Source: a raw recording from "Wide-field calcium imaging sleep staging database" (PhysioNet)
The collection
GCaMP recordings of 12 mice at 16.81 Hz, divided into 10 s epochs that the authors scored as wake, NREM sleep, REM sleep or artefact. This is one recording of many, and nobody chose it for what it shows, so it may be uneventful.

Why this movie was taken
It is part of that sleep-staging collection. It shows live widefield calcium imaging of the whole dorsal cortex of mouse Ms12, as processed by the authors; the front of the brain appears to be up. This minute was picked to hold a change of state if there was one: the authors scored 0-30 s as REM sleep and 30-60 s as awake. Grey level is GCaMP signal change: mid-grey is baseline, white +7.7%, black -7.7%; outside the brain is black. One contrast is used throughout, set for this movie alone. There are 504 frames over 60 s (about 0.12 s each), each the mean of 2, enlarged 4-fold. Scale not recorded. Single cells are not resolved. The whole-brain mean appears to have been removed, so shared slow waves are hidden and regions can look opposed. No stimulus is mentioned.
Question the movie can be used to ask: does the spatial pattern or timing of cortical calcium signal differ between the epochs scored as REM sleep and as awake, and if so, where and when?

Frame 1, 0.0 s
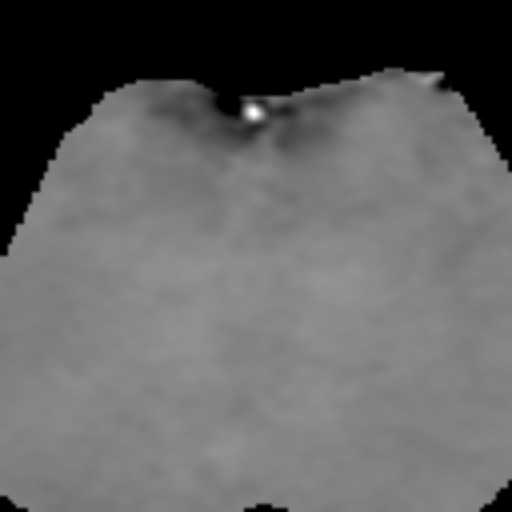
The dorsal cortex of both hemispheres is being filmed through its GCaMP signal, which rises when spiking and synaptic input let calcium into neurons. Each patch sums many cell bodies and much neuropil, mostly superficial. From front to back the field should run from frontal and motor areas through somatosensory cortex to retrosplenial and visual cortex, with matching areas linked across the callosum. Brainstem and basal forebrain circuits set the state: in REM, cholinergic drive keeps cortex activated while monoaminergic neurons fall nearly silent; on waking, noradrenaline and other arousal signals return along with sensory and motor engagement. The recording asks whether that switch, scored at 30 s, redistributes cortical activity.

The mouse is now in scored REM, and most of its cortex sits close to baseline, with weak, smooth differences and a slight relative elevation in central and posterior areas. Medial frontal cortex is lower on both sides of the midline, which could be a real bilateral frontal dip, though mean removal makes it only relative. The compact, extreme spot at the anterior midline, beside an equally extreme dip, is too sharp for a cortical area and probably reflects a large vein or movement at the window edge. One frame cannot identify REM by itself.

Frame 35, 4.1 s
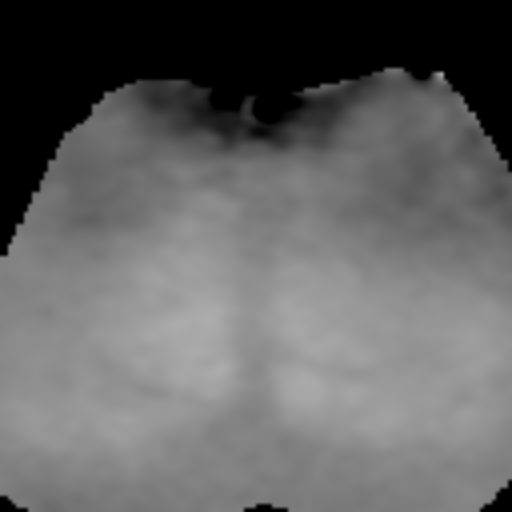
The posterior and medial cortex becomes abruptly more active in both hemispheres, while anterolateral, probably orofacial motor and sensory, cortex falls below it. A modest posteromedial elevation is already present, swells to about +1.5% at 2.7 s and eases to about +1.2% by 3.3-3.7 s. It then jumps to about +2.4% within roughly 0.3 s as anterolateral cortex drops to about -2%. So fast a paired step looks like a bout within REM rather than a drift. The raised territory flanks the midline, probably retrosplenial and medial parietal cortex, and spreads laterally toward visual areas. Its mirror symmetry fits callosal coupling or shared thalamic and cholinergic drive.

In other mouse imaging work, retrosplenial and visual cortex are most active and motor cortex suppressed in REM (PMC9653484), which agrees with this pattern but does not prove it. The anterolateral dip may be partly produced by mean removal. The low midline strip and fine dark lines look like the sagittal sinus and its tributaries. They rise with the cortex but less than it does, as expected where blood masks fluorescent tissue, so they are not separate evidence of a blood-volume change, and the step is too fast for one. The anterior midline spot flips sign within 0.7 s, strengthening the artefact reading and making the adjacent, deepening frontal dip less trustworthy.

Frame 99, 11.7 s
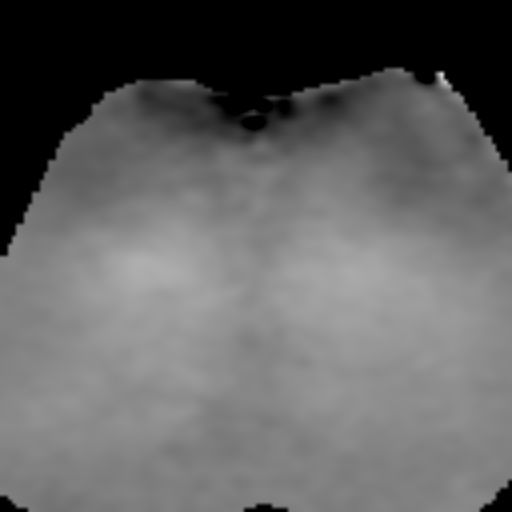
The cortex adds paired central activation to a posteromedial elevation that persists within scored REM. From its 4-6 s peak of about +2.2%, retrosplenial and medial parietal cortex eases to about +1.2% by 10 s, but does not return to baseline. Between about 10.4 and 10.8 s, central fields in both hemispheres step from +1.3% to about +2%, the left more compact, probably in limb or trunk somatosensory cortex near its motor border. Posteromedial cortex stays near +1.3% through that step. Relative activity therefore moves forward because a second network is recruited on top of the first, not by a travelling wave or a simple replacement.

Callosal or shared thalamic input could pair the patches. Twitch-driven sensory feedback, known in REM, is possible, but no movement record tests it. Lateral posterior cortex is about twice as high on the right as on the left from 4 to 10 s, although the left counterpart lies near the edge of the imaged field, so unequal coupling is uncertain.

The anterolateral dip recovers from about -2% to -1% in step with the posterior decline, so the two behave as opposed parts of one pattern, through network competition or mean removal. The vessel lines fade as the surrounding cortical signal falls, as expected if they simply dilute it.

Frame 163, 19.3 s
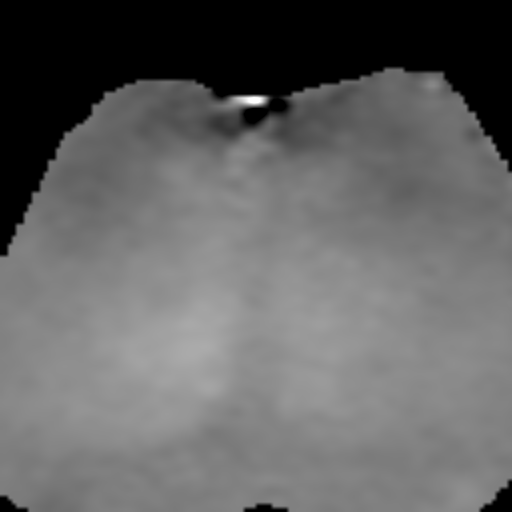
The cortex returns to posteromedial dominance while still in scored REM, now with a left bias. The paired central, probably somatosensory, fields hold near +2% through 13.0 s, then weaken and broaden into a shallow bilateral elevation by 15.5-16.8 s, with posteromedial cortex still about 1% above baseline. Between 16.9 and 17.9 s left medial parietal and retrosplenial cortex doubles to about +2.4% and posterolateral, probably visual, cortex rises with it, while the central fields fall to about +0.5%. The left patch is still near +2.2% at 19.3 s, so this is a sustained bout.

Here the networks do trade places within about a second, over a posteromedial elevation that never disappears. The left posteromedial signal has been about 1.2 times the right since the start, which may be unequal indicator or optical gain. In this bout the ratio reaches about 1.4, and posterolateral cortex is also left-biased, so local recurrent activity or unequal thalamic input probably adds to the drive shared by both hemispheres.

The band behind the posterior activation stays near baseline. It fluctuates with the midline venous signal rather than with cortex, so it probably lies behind visual cortex, over midbrain and transverse sinuses, and says nothing about visual cortex. Anterolateral cortex drops again as the posterior patch rises, but mean removal could create part of that opposition.

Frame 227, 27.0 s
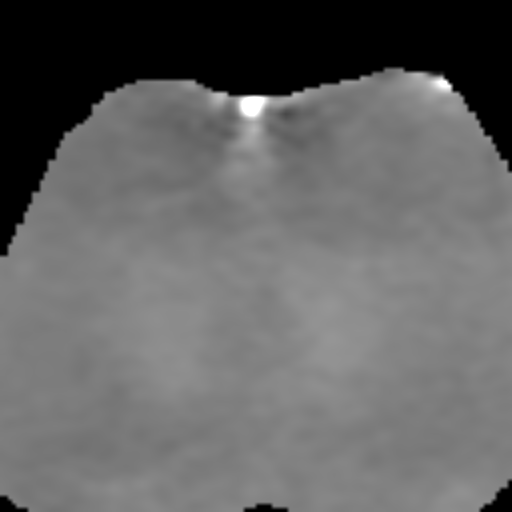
The cortex keeps its REM-like posteromedial elevation for most of this interval, then loses it in a single step near the end. The bout already under way at 19.3 s continues, with retrosplenial, medial parietal and more lateral posterior cortex raised in both hemispheres until about 20.4 s. By 21.8 s the activation contracts toward paired parietal and central somatosensory territory, still stronger on the left. A broader right central field stands out at 23.5-24.5 s while the left focus sits further back, so the extra left bias was temporary. Posteromedial cortex remains about 1.1-1.5% above baseline until roughly 26.4 s. Between 26.5 and 27.0 s it falls to about +0.5% and posterolateral cortex drops below baseline, leaving only faint paired patches.

Changing local or thalamic input to each hemisphere could explain the shifting balance. The anterolateral dip shrinks along with the posterior activation, keeping the opposition seen throughout REM, through coupled networks or mean removal.

Flat contrast need not mean a quiet cortex, because activity shared by all areas is hidden. This loss is unlike the earlier lulls at 3.3 and 10.4 s, when posteromedial cortex stayed above +1%. It could mark the start of the exit from REM, although 10 s scoring leaves the exact transition time uncertain.

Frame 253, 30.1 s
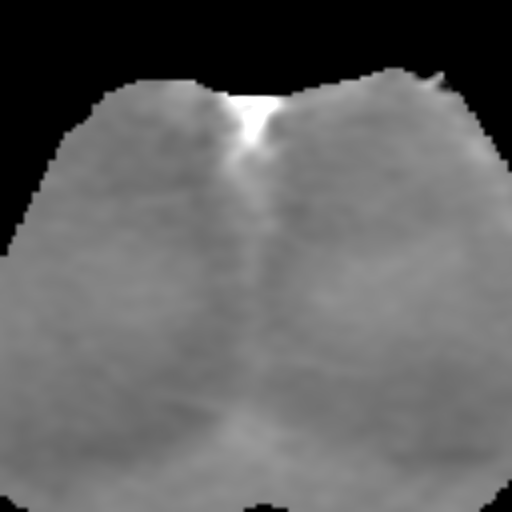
The cortex leaves its REM pattern in two steps before the scored switch to waking. The posteromedial fall that began near 26.5 s ends by 27.4 s, with posterolateral cortex, probably visual, below baseline. Paired central, probably somatosensory, fields then stand out from 28.0 to 29.0 s because the surrounding cortex has dropped, not because they strengthen: they stay near +0.6%. After about 29.2 s posteromedial cortex falls again, crosses baseline and is near -0.8% at 30.1 s, most strongly on the left, while the left central field fades and the right stays broad. The central pairing had appeared during REM, so it is not specific to waking.

The anterior midline and a triangular posterior region where the hemispheres diverge rise from 28.2 s, accompanying the second step. This suggests a vascular change along the sagittal sinus and its posterior junction. In other mice, arterioles widely dilated in REM constrict within seconds of waking (PMC7758068); falling absorption by blood could produce this rise, though imperfect haemodynamic correction or brain movement could too. A similar rise occurs in a recording of this mouse scored awake throughout, so it does not itself mark awakening. Awakening may have begun about 3 s before the epoch boundary, but no EEG or muscle trace here confirms it.

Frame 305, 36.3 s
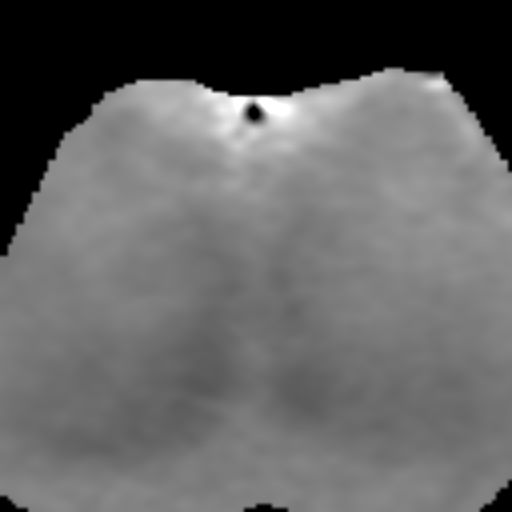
The awake-scored cortex settles into a front-to-back arrangement roughly opposite to the main REM pattern. Retrosplenial and medial parietal cortex is already about 1% below baseline by 30.7 s, holds there to 33 s, then deepens to about -1.6% by 36.3 s as paired low patches beside the midline. The paired central, probably somatosensory, fields outlast the scored switch, are clearest on the right at 33 s and fall close to baseline after 33.4 s. Frontal and anterolateral cortex climbs mainly after about 34 s, reaching about +0.8 to +1%. The posterior and frontal halves of the arrangement therefore arrive several seconds apart.

In other mice, motor cortex is more active in waking and suppressed in REM, while retrosplenial cortex does the reverse (PMC9653484). Waking probably withdraws the drive that engaged retrosplenial cortex in REM and recruits frontal and orofacial sensorimotor circuits, perhaps with facial movement, though no behaviour is recorded. Mean removal could exaggerate the opposition, and the frontal rise closest to the unstable anterior spot is unreliable.

The raised posterior venous junction peaks at 33.5 s and collapses within about 0.7 s, leaving only the anterior strip raised, while the posterior dip persists. The two therefore do not share a single vascular cause, although slower blood-volume change may still contribute to the dip.

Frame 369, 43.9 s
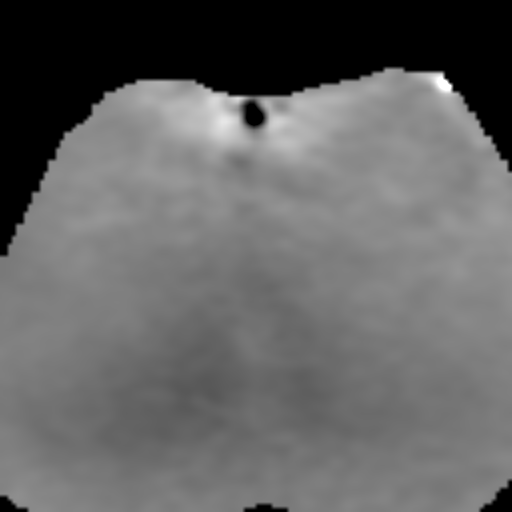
The awake-scored cortex holds its front-to-back arrangement for the whole interval, with no return of the REM-like posteromedial activation. Retrosplenial and medial parietal cortex remains low in both hemispheres, reaching about -2% on the left and -1.7% on the right at 40.7-43 s, with the dip extending posterolaterally toward visual areas. The left signal is the larger by about the same factor as for most of the REM elevation, so this bias need not mean more inactivation there. The dip extends somewhat forward by 41.4 s, then its borders soften by 43.9 s, while frontal and anterolateral cortex stays about 1% high.

In REM the same territory could change by most of a percent within about half a second; here no step is that large. This fits a steadier waking drive, probably sustained arousal input favouring frontal and sensorimotor circuits. However, one waking bout cannot separate state from chance, and mean removal leaves the dip only relative.

The slowness also suits a haemodynamic contribution. The vessel-like line within the left dip and the midline strip do not argue for one, because both fall with the cortex, only less, just as they rose less than it in REM. The medial frontal elevation shrinks slightly beside the still unstable anterior spot, so that part is weak evidence for neural activity.

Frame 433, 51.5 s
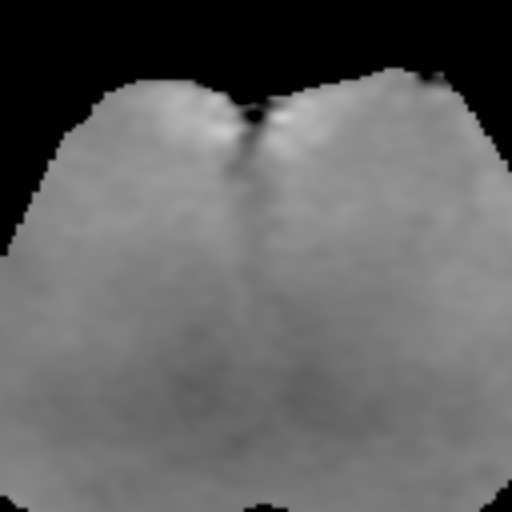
The awake-scored cortex keeps its front-to-back arrangement, but the posterior dip becomes shallower and more even between hemispheres. Retrosplenial and medial parietal cortex stays low, yet recovers from about -1.8% at 46.9 s to -1.4% at 48.3 s and -1.2% by 51.5 s, as the left bias fades and the dip becomes a soft bilateral field reaching toward visual areas. About 20 s without REM-like posteromedial activation favours a sustained waking configuration, although its weakening could mean arousal drive is easing or a slow blood-volume signal is recovering.

The main new event runs along the midline venous system. The posterior junction where the hemispheres diverge rises briefly near 44-45 s. Between about 46 and 48 s that junction, the anterior midline strip and the unstable spot all drop together and stay low. Their shared timing over most of the brain's length suggests more blood absorbing light along the whole sagittal sinus, or the brain shifting beneath it, rather than activity in one cortical area. Medial frontal cortex brightens again on both sides, so its shrinkage at 43.9 s was temporary, but this vascular border still makes a neural reading uncertain. The posterior dip becomes shallower as the sinus signal falls, so the two do not move in the same direction, though their matching times mean a common trigger cannot be excluded.

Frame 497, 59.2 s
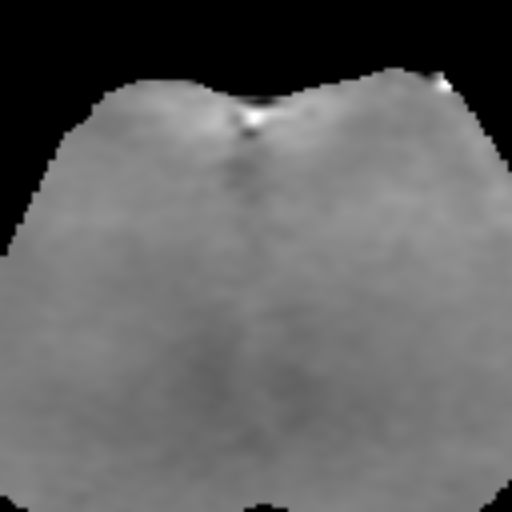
The awake-scored cortex keeps retrosplenial and medial parietal areas below frontal and lateral cortex to the end, apart from one brief easing. The paired posterior dip deepens to about -1.5% at 54.4 s, gathers closer to the midline by 56.7 s, then shallows to about -0.6% at 58.0 s without becoming an elevation, and is back near -1.1% by 59.0 s. Waking thus still modulates this network over a second or two, around a lower relative level than in REM. Right lateral cortex, probably whisker somatosensory, rises to about +1.6% at 55.2-56.7 s and then subsides; whisking or touch could drive it, but nothing here records either. Its left counterpart lies at the edge of the imaged field, so the rise cannot be called one-sided.

The anterior midline strip nearly vanishes at 55.3 s, returns by 56.7 s and weakens again by 59.2 s. On this scale it follows the anterior spot and the posterior venous junction, so the whole sinus seems to be involved, through changing blood volume or the brain moving beneath it.

Across this minute, REM kept posteromedial cortex relatively high, with stronger bouts, and waking kept it low, with the change beginning near 26.5 s. One transition with the mean removed cannot establish a general state difference.

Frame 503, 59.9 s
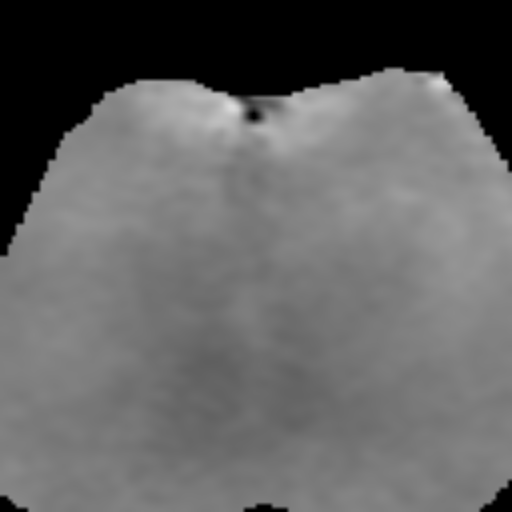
The awake-scored cortex holds its configuration through the final 0.7 s, with no new regional activation. Retrosplenial and medial parietal cortex stays about 1.1% low on both sides of the midline, while frontal and lateral cortex remains mildly higher. The small changes in depth and extent of the dip are no larger than the variation between neighbouring moments, so the recording ends without a return toward the REM pattern.

The anterior midline spot reverses sign almost every 0.12 s, far too abruptly and locally for a GCaMP population signal. A vessel edge shifting with breathing or heartbeat is a likely source, though sampling this coarse could alias the pulse. The low strip behind it persists through these reversals, so it does not share the spot's fastest component, which is probably local movement. The slower component shared along the sinus could still reflect venous blood volume. Medial frontal cortex also wavers beside the spot, so its slight brightening at the end is not secure neural evidence.

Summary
The dorsal cortex works as linked areas in two hemispheres, joined through the callosum and thalamus. Brainstem and basal forebrain arousal circuits set its state, and GCaMP reports each area's summed activity relative to the whole-brain mean.

In scored REM, retrosplenial and medial parietal cortex stayed relatively active until about 26.4 s, with stronger bouts at about 4-8 s and 17-20.4 s (left-biased). Anterolateral cortex fell whenever it rose. Paired central, probably somatosensory, fields joined it at 10.5-14 s, then faded as the second bout began. Networks therefore shifted within about a second, over a lasting posteromedial elevation.

The exit from this pattern came in two steps. Posteromedial and posterolateral cortex dropped at 26.5-27.4 s, then fell below baseline from about 29.2 s while the midline venous signal rose. The central fields stood out only because their surroundings fell. Frontal and anterolateral cortex climbed after about 34 s. By 36.3 s the awake-scored cortex had settled with retrosplenial and medial parietal areas low and frontal areas high, and this lasted to 59.9 s, easing briefly near 58 s. Waking probably favours frontal and sensorimotor circuits over the posteromedial network, although blood volume may contribute.

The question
The movie answers partly. Within this minute, spatial pattern and timing both differ. Posteromedial cortex averaged about +1.5% from 0 to 26 s and -1.4% from 36 to 60 s, and the two ranges did not overlap; anterolateral cortex did the reverse (about -1% and +0.9%). REM changes were more abrupt, with steps at 3.9, 10.5 and 17 s, but overall variability of the posteromedial signal was only slightly greater in REM. The change runs from about 26.5 to 36 s, with 30.1 s an intermediate pattern.

Another recording of this mouse, with the same scores, shows the same reversal, and other mice show high retrosplenial and low motor activity in REM and the reverse in waking (PMC9653484). Central pairing occurs in both states, and the REM start is weak. Two transitions in one mouse, mean removal and possible blood-volume signals prevent a general conclusion, and absolute activity cannot be compared.

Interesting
1. The REM-like pattern began to collapse about 3 s before the scored switch. In the other recording of this mouse the REM-like elevation also weakened near 27 s, but the main dip came near 35 s, after the same scored boundary. This suggests that 10 s scoring blurs the onset, although cortical arousal may also proceed in stages. Confidence is high in the timing, low in the cause. Aligning many transitions to continuous EEG, muscle and pupil records would test this.

2. The left posteromedial patch outweighed the right by about 1.4 times at 17-21 s, beyond the roughly 1.2-fold left excess found overall, which may be a gain difference. The right central field was broader by 24.5 s. Local or unequal thalamic drive may act on top of shared neuromodulation, perhaps through one-sided twitches. Confidence is moderate in the asymmetry, low in its source. Limb and whisker video with thalamic or callosal silencing would help.

3. The sagittal sinus and its posterior junction rose together from 28.2 s. The junction collapsed at 33.5-34.2 s, and the whole midline dropped at 46-48 s. Venous blood volume may fall at arousal and later recover, but brain movement could mimic this, and a similar rise occurs in a recording of this mouse scored awake throughout. It is therefore not a marker of leaving REM. Confidence is high in the shared timing, low in the cause. Simultaneous reflectance imaging and a calcium-insensitive fluorophore, with motion tracking, would separate these explanations.

